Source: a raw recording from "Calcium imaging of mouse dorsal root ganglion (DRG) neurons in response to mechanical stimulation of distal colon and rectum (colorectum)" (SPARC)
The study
The authors remove mouse colorectum with its spinal nerves and T12 to S1 DRGs, keep them alive in warm Krebs solution, and stimulate the colorectum mechanically (distension, mucosal shear) and then chemically, to map which sensory neurons respond and where they lie.

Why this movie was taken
It is one of many routine recordings, not chosen for its content, and may be uneventful. It shows the S1 DRG of mouse 20200828 (zymosan group; sex and age not given). VGLUT2 sensory neurons express GCaMP6f (brighter when calcium rises); widefield. The file name suggests graded distension (15 to 60 mmHg), but this is not certain, and onset times are not recorded. Left: fluorescence as deposited, reduced in size. Right: the same field, aligned, showing each spot's rise over baseline relative to its surroundings (black none, white 7%), lightly smoothed. It hides field-wide changes; movement, focus shifts or debris can light it up, and rings or crescents are probably dust. One frame in 7 of 1225 was kept (175 frames), so brief events may be missed. No time stamps (complete recordings in this series last about 30 to 35 s) or scale.

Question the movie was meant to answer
Do any neurons in this ganglion change their calcium signal during the colorectal stimulus, and if so which, when and for how long?

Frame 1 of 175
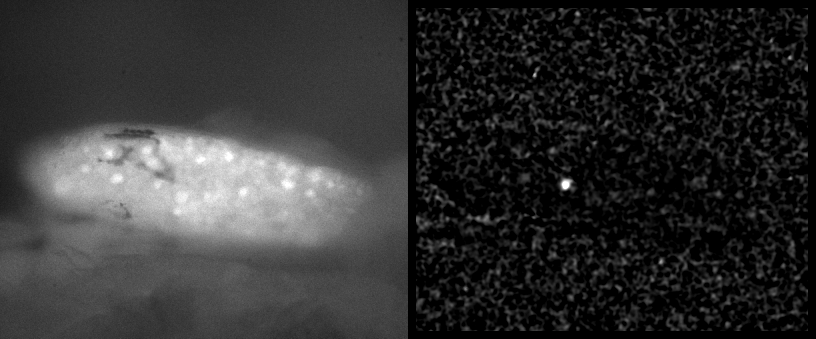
The S1 ganglion holds the cell bodies of sensory neurons whose axons run out to the pelvic organs and other sacral targets and in to the spinal cord. Only some of them supply the colorectum. When distension stretches an afferent ending in the gut wall, mechanically gated channels depolarise it. In DRG neurons generally, the resulting spikes travel along the axon and can invade the soma, where voltage-gated calcium channels open and GCaMP6f brightens. The experiment therefore uses somatic calcium to ask which neurons fire to the stimulus; zymosan, used elsewhere to sensitise colorectal afferents, might lower their thresholds.

The ganglion glows throughout, with scattered brighter round somata over a haze of out-of-focus cells. Standing brightness reflects GCaMP level, depth and resting calcium, so these bright cells need not be active. The dark branching patches are probably pigment cells or vessels on the capsule.

One neuron in the middle of the ganglion's left half is already above its baseline: its compact, soma-sized signal coincides with a modest round cell, while its neighbours stay at noise level. It may be firing spontaneously, recovering from earlier activity or already responding to the stimulus; without an onset time, this frame cannot say which.

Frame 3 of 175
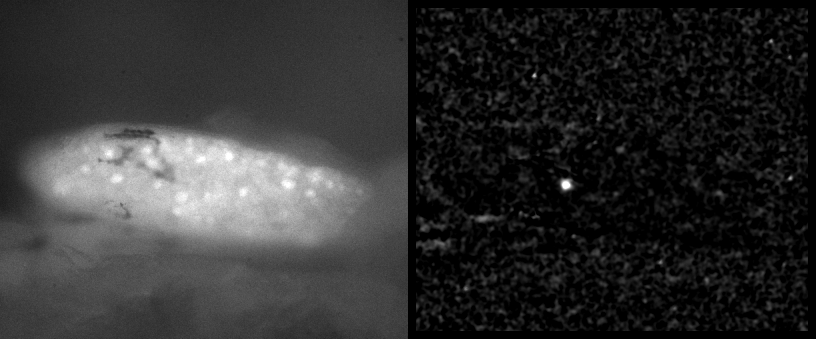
The same single neuron keeps its calcium raised, and no other soma clearly joins it. Its compact signal stays fixed on the modest round cell through the interval, about 0.4 s if this recording has the usual length, so it is not a one-frame flicker. GCaMP6f reports calcium with a lag, and a soma clears calcium slowly, so this could be continued firing or the tail of a burst that ended before the movie began. The signal is at or near the top of the display range, which would hide a modest further rise or early decay.

The neighbouring neurons, including those with brighter standing fluorescence, stay close to noise. That argues against a broad recruitment of S1 afferents so far, though subthreshold activity or single spikes could escape detection. The faint streaks along the tissue below the ganglion follow an edge rather than a soma and probably reflect slight movement.

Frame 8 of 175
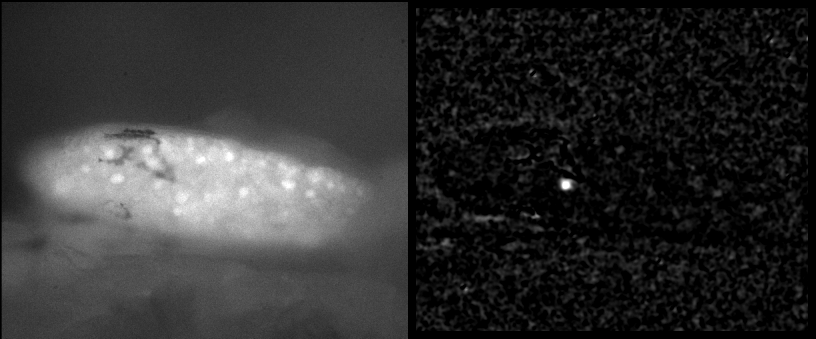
The whole ganglion jumps sideways within the last few tenths of a second, probably because the colorectum has just been distended and pulls on its nerve. The tissue moves by roughly a quarter of a soma's width relative to the dust on the optics, which fits a sudden pull better than slow drift. A second recording of this ganglion, made with the same kind of stimulus, jumps at the same point after its start, as a timed pressure step would and random bath flow would not. One jump cannot prove it, but it is a candidate stimulus onset.

The first neuron's calcium was already high before the jump and stays high through it, for more than a second in all, assuming the usual recording length. Its activity therefore began without this stretch, and spontaneous firing, or clearance after an earlier large burst, becomes more likely. The display is saturated, so a small change could be hidden. The faint skirt on one side of its signal fits displacement better than calcium spreading to a neighbour.

No second soma has responded yet, but a spike burst would need a few tenths of a second to build a visible somatic signal. The weak patch beside the pigment is not convincing as a responding neuron.

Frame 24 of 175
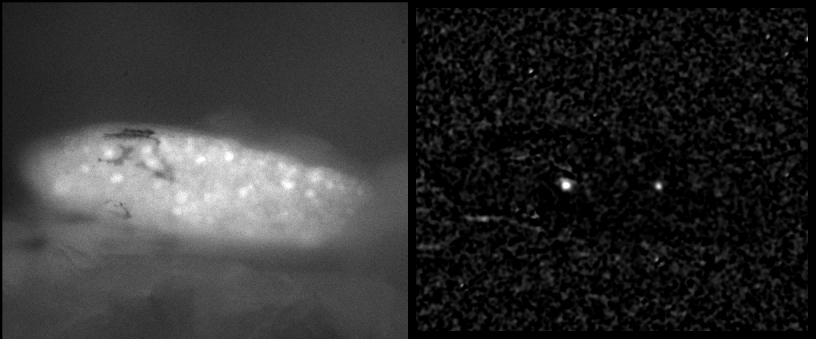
A second neuron, near the middle of the ganglion, now fires, starting about half a second after the tissue jumped (assuming the usual recording length). Its soma emerges from the noise, gains several percent over its surroundings within about another 0.7 s, sags to roughly half, then climbs to a higher peak by the end. GCaMP6f follows calcium with a short lag, so two bursts, or one discharge whose rate fluctuates, would give this shape. The ganglion holds its displaced position throughout, so displacement, which acts at once, cannot explain a delayed signal that rises and falls in one compact cell.

If the jump marks distension of the colorectum, this is what a colorectal afferent should do: its endings are stretched, it fires during the held pressure, and calcium accumulates in the soma. One coincidence does not exclude spontaneous firing.

The first neuron stays active, now for over four seconds, but it is slowly losing calcium; its saturated display hides most of this. It was high before the jump and declines during it, so it does not behave like a cell recruited by this stretch. The different onsets also argue against one shared artefact. Other somata show no convincing rise.

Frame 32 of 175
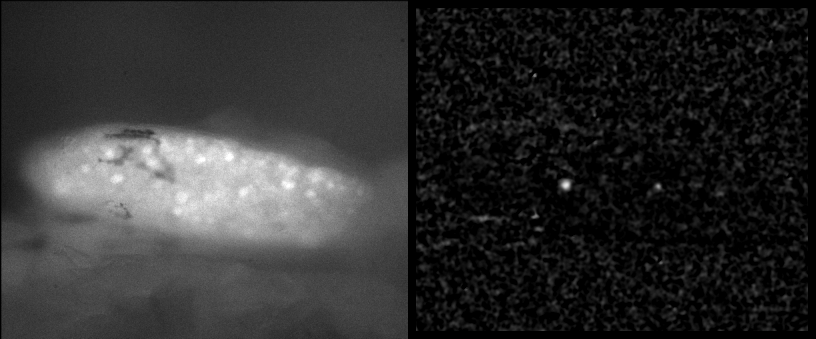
The second neuron keeps firing at a reduced level while the ganglion stays displaced, and the first neuron clearly loses calcium. The second cell's signal drops by about a third within half a second, assuming the usual recording length, then fluctuates around that level instead of dying away. That fits an early burst followed by slower, continued firing, as a stretch-sensitive afferent does when it partly adapts to a held pressure. Simple clearance after one burst would have kept falling.

The first neuron declines more steadily. Its saturated core shrinks and dims, so the display now reveals a real fall. Its spiking has probably slowed or stopped, letting pumps, exchangers and mitochondria remove calcium faster than it enters; GCaMP6f unbinding adds lag. The fall starts while the tissue is still in its displaced position, so movement does not explain it. Because this cell was already high before the tissue jumped, adaptation to that stretch is a poor explanation, and the tail of spontaneous activity fits better.

At the very end the ganglion begins to slide back, perhaps as the pressure is released. No new soma has joined.

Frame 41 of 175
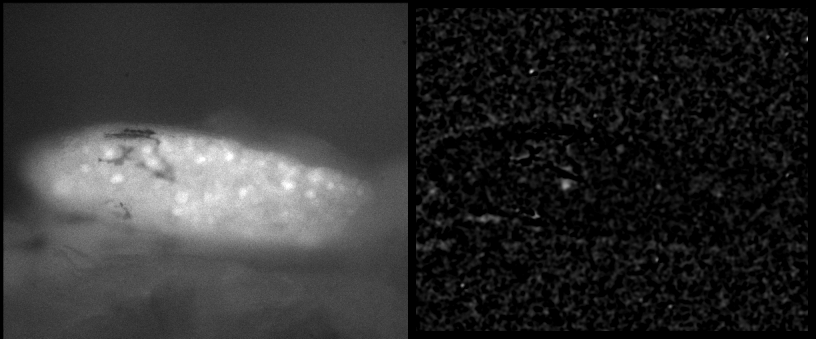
The second neuron fires once more just as the ganglion returns to its starting position, then falls almost silent, and starts to rise again as the ganglion is pulled a second time. Its signal rebounds to near its earlier peak, drops over the next second or so (assuming the usual recording length) to a faint residue, and climbs again in the last two frames. The tissue has already settled back when most of this fall occurs, so the fall is calcium clearance after firing slowed, not displacement. If the return marks release of pressure, this is an off-response or last spikes followed by rest; if the second jump marks the next pressure step, the new rise is the start of another response.

The first neuron falls, pauses with a slight rebound, then dims further to about half of the display range. Its last drop coincides with the second jump, so that step's exact size is uncertain, but the decline had begun long before. It continues regardless of whether the tissue is at rest or displaced, which separates it from the second neuron. No other soma has started a convincing rise.

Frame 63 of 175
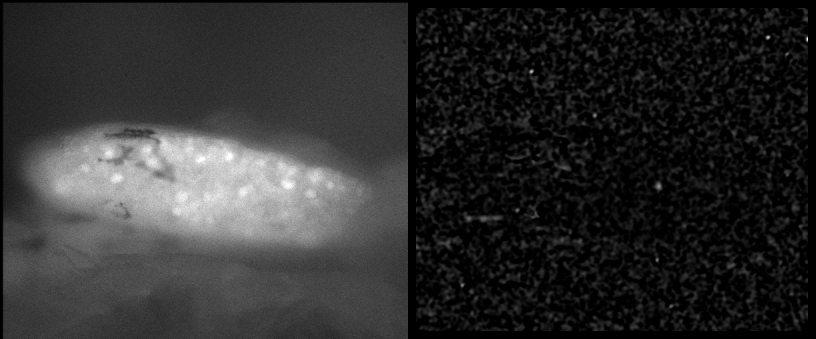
The second neuron responds again while the ganglion is held in its displaced position. After a brief dip, its signal climbs steeply within about half a second, stays high for over a second (assuming the usual recording length), then drops to about half and recovers twice. Successive bursts, each loading the soma with calcium that is then removed, explain this. The tissue moved just before this response and then stayed put, so the jump may have triggered the firing, but movement cannot draw these rises and falls. A second response within a second of a second jump makes a distension-sensitive afferent more likely than a chance burst, although irregular spontaneous firing is not excluded.

The first neuron meanwhile completes a slow return to resting calcium. Its residual signal fades over roughly two seconds and then stays in the noise. It shows no new rise with the second jump, so it is not following the stretch that seems to drive its neighbour. The smooth tail looks like extrusion and buffering after firing has ended.

No other soma convincingly joins. Neighbouring somata, including brighter ones, stay near their baseline, so whatever pulls the ganglion is not exciting its neurons generally.

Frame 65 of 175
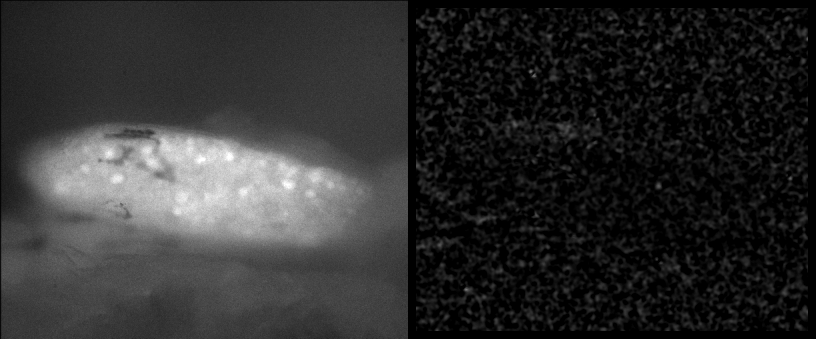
The second neuron is losing calcium as the ganglion slides back to its starting position, and the first stays at rest. The second cell's signal falls to about half of its recent rebound over some 0.4 s (assuming the usual recording length) but is still clearly above noise. Calcium clearance as firing slows explains this; the decline starts before the tissue moves and is too gradual for a position artefact alone. If the slide marks the end of a pressure step, the afferent may be falling quiet because its endings are no longer stretched.

Specks outside the tissue break up, the outlines along the pigment nearly disappear, and a faint, broad glow appears along the ganglion's upper border, all at the moment of the slide. The glow spans many cells without a soma-shaped core, so it is edge displacement and not a group of neurons firing together. No new neuron convincingly joins.

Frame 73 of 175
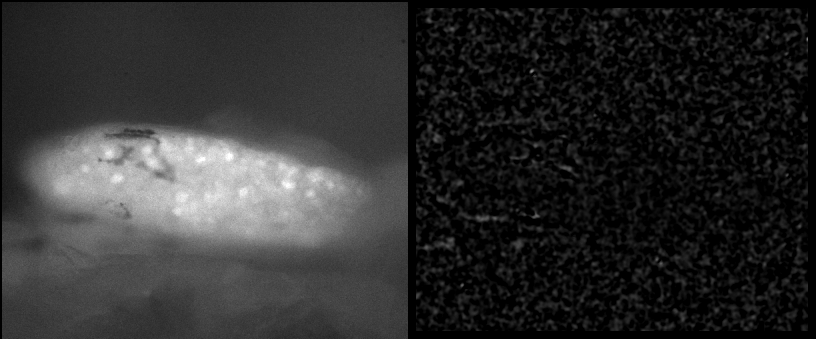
The second neuron clears its calcium while the ganglion sits in its starting position. Its signal fades smoothly over about a second (assuming the usual recording length) into the noise, with no new burst until the last frame. The tissue is nearly still during this decline, so pumps and buffers removing calcium after firing stopped are the best explanation. Sparse spikes could still sit below detection, and a small residue above its starting level may remain.

This is the second time that the cell has gone quiet soon after the ganglion slid back. Twice firing while the tissue is pulled and twice resting when it is released fits an afferent driven by stretch of the colorectum. The first neuron stays at rest through both positions.

In the last frames the ganglion is pulled again: the glow along its upper border, steady until then, collapses quickly, and thin outlines return along the pigmented branches. That exchange reflects displacement of edges, not shared neuronal activity. A tiny flickering point just below the ganglion's edge is probably not a neuron. No other soma shows convincing calcium entry.

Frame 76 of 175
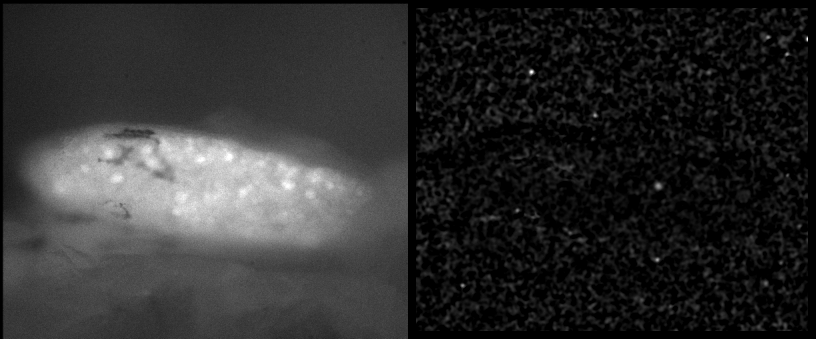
The second neuron fires again, within a few tenths of a second of the ganglion's third pull (assuming the usual recording length). Its soma brightens steeply over the interval as the same compact spot, beside a brighter round cell and hardly distinct when at rest. Spikes opening voltage-gated calcium channels in the soma explain this.

The timing is the informative part. Specks outside the ganglion brighten and the upper-border glow disappears because the tissue has again left its starting position. This is the third such pull, and the cell has begun a calcium rise soon after each of them, which strongly suggests that the pull and the firing share one cause, a step of colorectal distension. Displacement could add a little to this particularly fast rise, but the cell's earlier rises lagged the movement by several tenths of a second and then fluctuated while the tissue held still.

The first neuron stays at rest, and no other soma convincingly joins, so this third pull has recruited no visible new afferent so far.

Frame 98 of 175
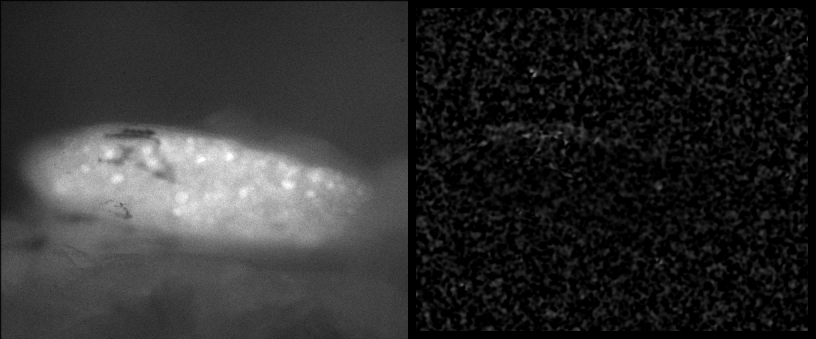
The second neuron fires in repeated bursts for as long as the ganglion stays displaced. From its first peak the signal sags to about half over a second (assuming the usual recording length), rises back to its peak, falls to a quarter, then makes two smaller recoveries before the interval ends. Each recovery needs fresh calcium entry, and each fall is extrusion and buffering between bursts. Specks outside the ganglion stay bright throughout, so the field was steady and displacement cannot draw this pattern. A low-rate, irregular discharge during a held pressure would look like this; other work describes colorectal afferents firing only a few spikes during seconds-long stimuli near threshold (PMC6513768).

In the last few tenths of a second the ganglion slides back: the specks break up, and the upper-edge glow and the outlines along the pigment return together. This repeats the earlier releases and is not group firing. The second neuron is still partly raised at that moment.

A faint soma-sized patch below the pigment, at the first neuron's place, flickers twice but is too weak and brief to count as renewed firing.

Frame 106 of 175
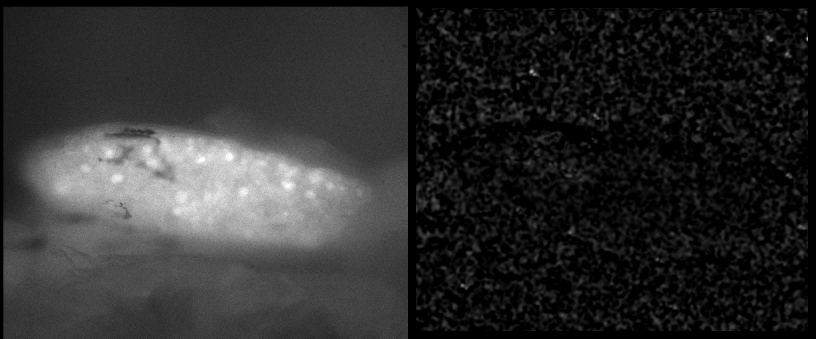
The second neuron clears its calcium once the ganglion is back in its starting position, the third time it has done so. Its signal fades into the noise over about half a second to a second (assuming the usual recording length), with no new burst for the rest of the interval. The tissue holds still during the fade, so it reflects calcium removal after firing stopped, although sparse spikes could go undetected. The first neuron also rests.

Then comes the largest mechanical event so far. The glow along the ganglion's upper border holds for about a second, collapses within a few tenths of a second, and gives way to a band darker than its surroundings as the whole field jumps further than in any of the three earlier pulls. A reversal confined to the border fits tissue shifting, and further weakens any reading of that glow as group firing. Coming after a pause like the earlier ones, the jump is probably the next and strongest pressure step.

No soma visibly brightens with the jump yet. That is expected even of a responding cell, because spikes and the calcium signal take a few tenths of a second to build.

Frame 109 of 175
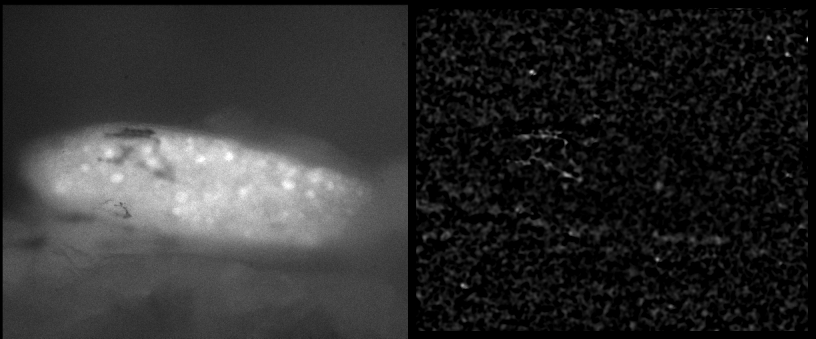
The second neuron starts to fire again about 0.2 s after the largest pull on the ganglion (assuming the usual recording length). Its soma emerges from the noise and strengthens in each of the three frames, as the same compact spot near the middle of the ganglion. Spikes arriving along its axon and opening somatic calcium channels would give this steady climb. It is the fourth rise to follow a pull within a second, which fits an afferent driven by each step of distension better than irregular spontaneous firing.

The ganglion moves little after the jump. The dark band along its upper border persists while thin outlines sharpen along the pigmented branches and a faint streak forms along the lower border. These trace opposite edges and pigment rather than round cell bodies, so they reflect tissue being stretched or tilted, not neurons firing together. The rise in the second cell has no such counterpart and is confined to one soma.

A slight lift at the first neuron's place is too close to the noise, and too near the moving pigment, to count. The larger jump has so far recruited no other visible cell.

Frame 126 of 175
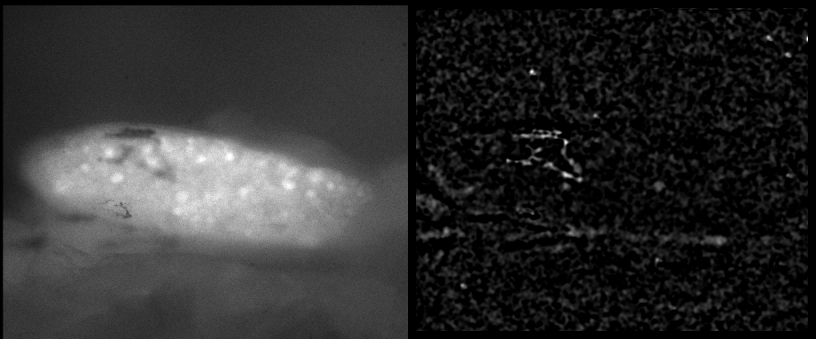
Both neurons are active in this interval: the second fires through most of the strongest pull, and the first begins to fire again near its end. The second neuron's signal rises over half a second, stays high for about two seconds (assuming the usual recording length), creeps to a late peak, then falls to about half. The ganglion is held in one position meanwhile, so continued firing fits, with the rate falling off at the end, perhaps through adaptation.

The first neuron's soma, just below the lower end of the pigment, climbs from the noise over the last second to a level like that of the second. The tissue is not jumping then, and equally placed spots on either side show no such rise, so this is real calcium entry although the bright pigment outline nearly touches it. It comes about three seconds after the pull began and had no counterpart in the earlier ones. It may be spontaneous firing, or a delayed response to the strongest stretch.

Streaks along the lower border, a curved band at the ganglion's left end and the pigment outlines grow slowly together, which fits continued slow stretching or tilting. No other soma convincingly joins.

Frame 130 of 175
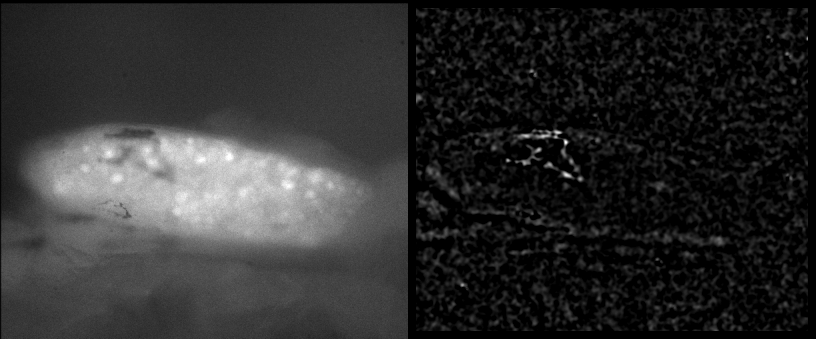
Both neurons peak briefly and then start to lose calcium, just before the ganglion is released. The second neuron's signal lifts again for about 0.4 s (assuming the usual recording length), then falls by about a third. A few more spikes, followed by clearance, explain this. The first neuron's compact patch just below the pigment strengthens slightly, then fades to half. Both falls begin one frame before the tissue moves, so they are at least partly real calcium removal.

The last step is less trustworthy because the ganglion shifts at that moment. Specks outside it weaken abruptly, the streaks along the lower border rearrange, and a thin line appears along the upper border, all within about 0.2 s. If this is the end of the strongest pressure step, it closely follows the end of firing.

The first neuron's short episode lasted only a second or two. It accompanied the late part of the strongest pull but not the earlier ones, so it cannot be assigned to the stretch with confidence. No other cell is visibly recruited.

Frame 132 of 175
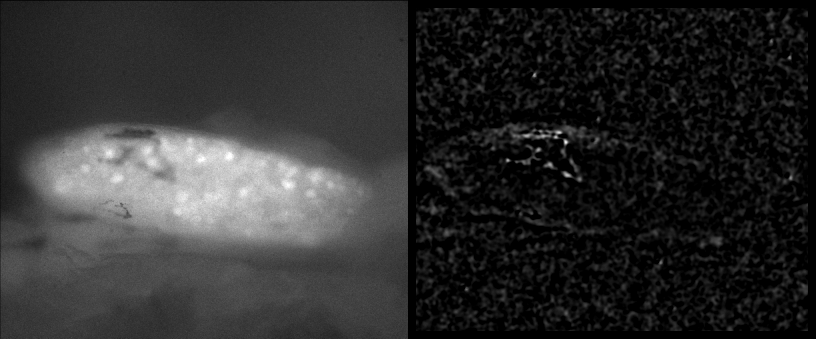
Both neurons continue to clear calcium as the ganglion returns to its starting position over about 0.4 s (assuming the usual recording length). The second neuron dims only a little and remains just above the noise, and the first neuron's patch below the pigment weakens further toward it. The slow pace fits extrusion and buffering after firing slowed or stopped; the movement itself is over faster than these signals fall.

The ganglion is sliding or tilting back across its long axis. The streaks along its lower border and the curved band at its left end weaken step by step, while a broad glow builds along the upper border and the pigment outlines dim slightly. Opposite borders changing in opposite directions is what displacement predicts, and the glow has no soma-shaped core, so it again does not indicate neurons firing together. It is the same glow that marked the earlier releases, so the pressure on the colorectum has probably just been let down. No soma begins a convincing rise, so this release evokes no visible off-response so far.

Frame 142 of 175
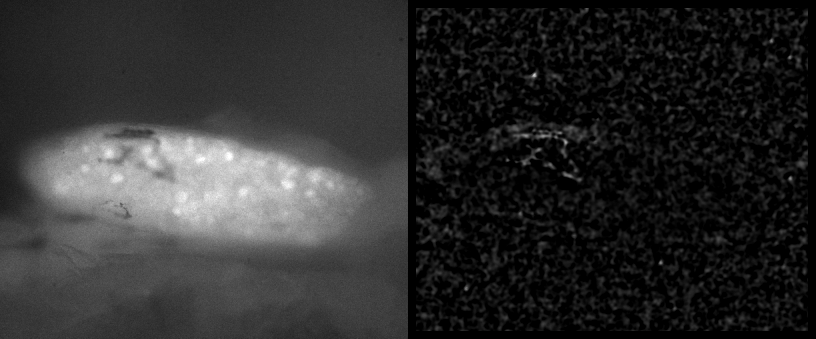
The second neuron finishes clearing its calcium within about the first 0.7 s (assuming the usual recording length) and then rests, as does the first. The fade is smooth while the field is steady, so it reflects calcium removal after the last spikes, although sparse spikes could still go unseen. No other soma shows a rise above the flicker.

For the fourth time, this cell has gone quiet soon after the ganglion slid back, and now it stays quiet longer than in the earlier pauses, when a new pull soon followed. That fits an afferent that fires while the colorectum is stretched and rests when it is not.

The ganglion meanwhile settles slowly. The streaks along its lower border fade over the first second or so, the curved band at its left end weakens more gradually, and the pigment outlines dim slightly while the upper-border glow persists. Slow elastic recovery after the strongest pull would explain this. A faint point that briefly strengthens beside the dark branched mark on the lower border is more likely residual movement than a neuron.

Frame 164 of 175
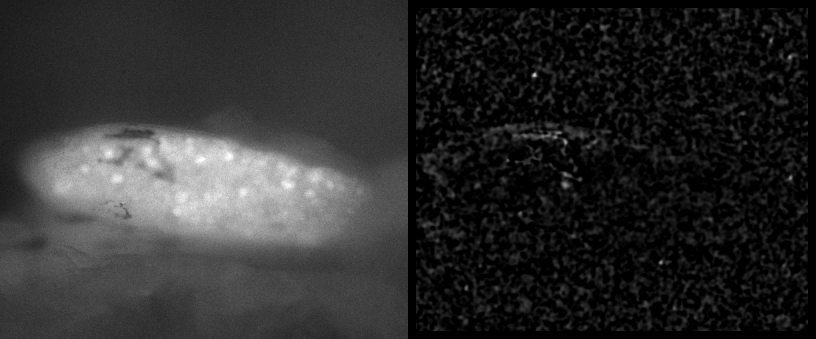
The first neuron begins another calcium rise, after roughly two and a half seconds of near quiet (assuming the usual recording length). It flickers at the edge of the noise, then its compact patch just below the lower end of the pigment emerges within about half a second, holds, and strengthens at the end. The signal lies where the first neuron's was at the start of the movie, and that soma also fades into the surrounding haze at rest, so the same cell is the simplest reading.

The pigment outlines, upper-border glow and specks outside the ganglion hold nearly steady throughout, so a new shift explains the rise poorly, and calcium entry during a few spikes fits better.

The timing separates this cell from the second neuron, which stays at rest. The ganglion has kept its released position for several seconds, so no new pull starts this activity. Spontaneous firing is the likeliest cause. A delayed after-effect of the strong stretch, or an input from another sacral target that did not move the ganglion, remains possible.

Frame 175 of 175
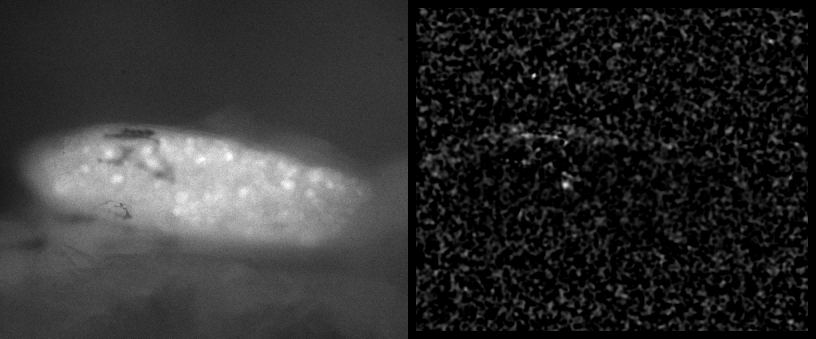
The first neuron takes up much more calcium, reaching about half to two-thirds of its level at the start of the movie. Its signal climbs over roughly a second and a half (assuming the usual recording length), with one steeper step, and stays near its peak for under a second. The pigment outlines and upper-border glow hold almost steady, so displacement cannot explain a rise confined to one compact cell. A weak phase followed by a climb fits a few spikes, then faster firing whose calcium adds up in the soma.

It dims over the last three frames, so clearance has probably begun; noise rises across the field only in the last one. Its end is not recorded.

The second neuron stays at rest. Two neurons were therefore active, and in different ways. The second fired during each of four pulls on the ganglion and rested otherwise, as a colorectal afferent should during stepped distension. The first was active before the first pull and again seconds after the last, so its main activity is more likely spontaneous. The broad lack of recruitment fits the small share of S1 neurons that supply the colorectum.

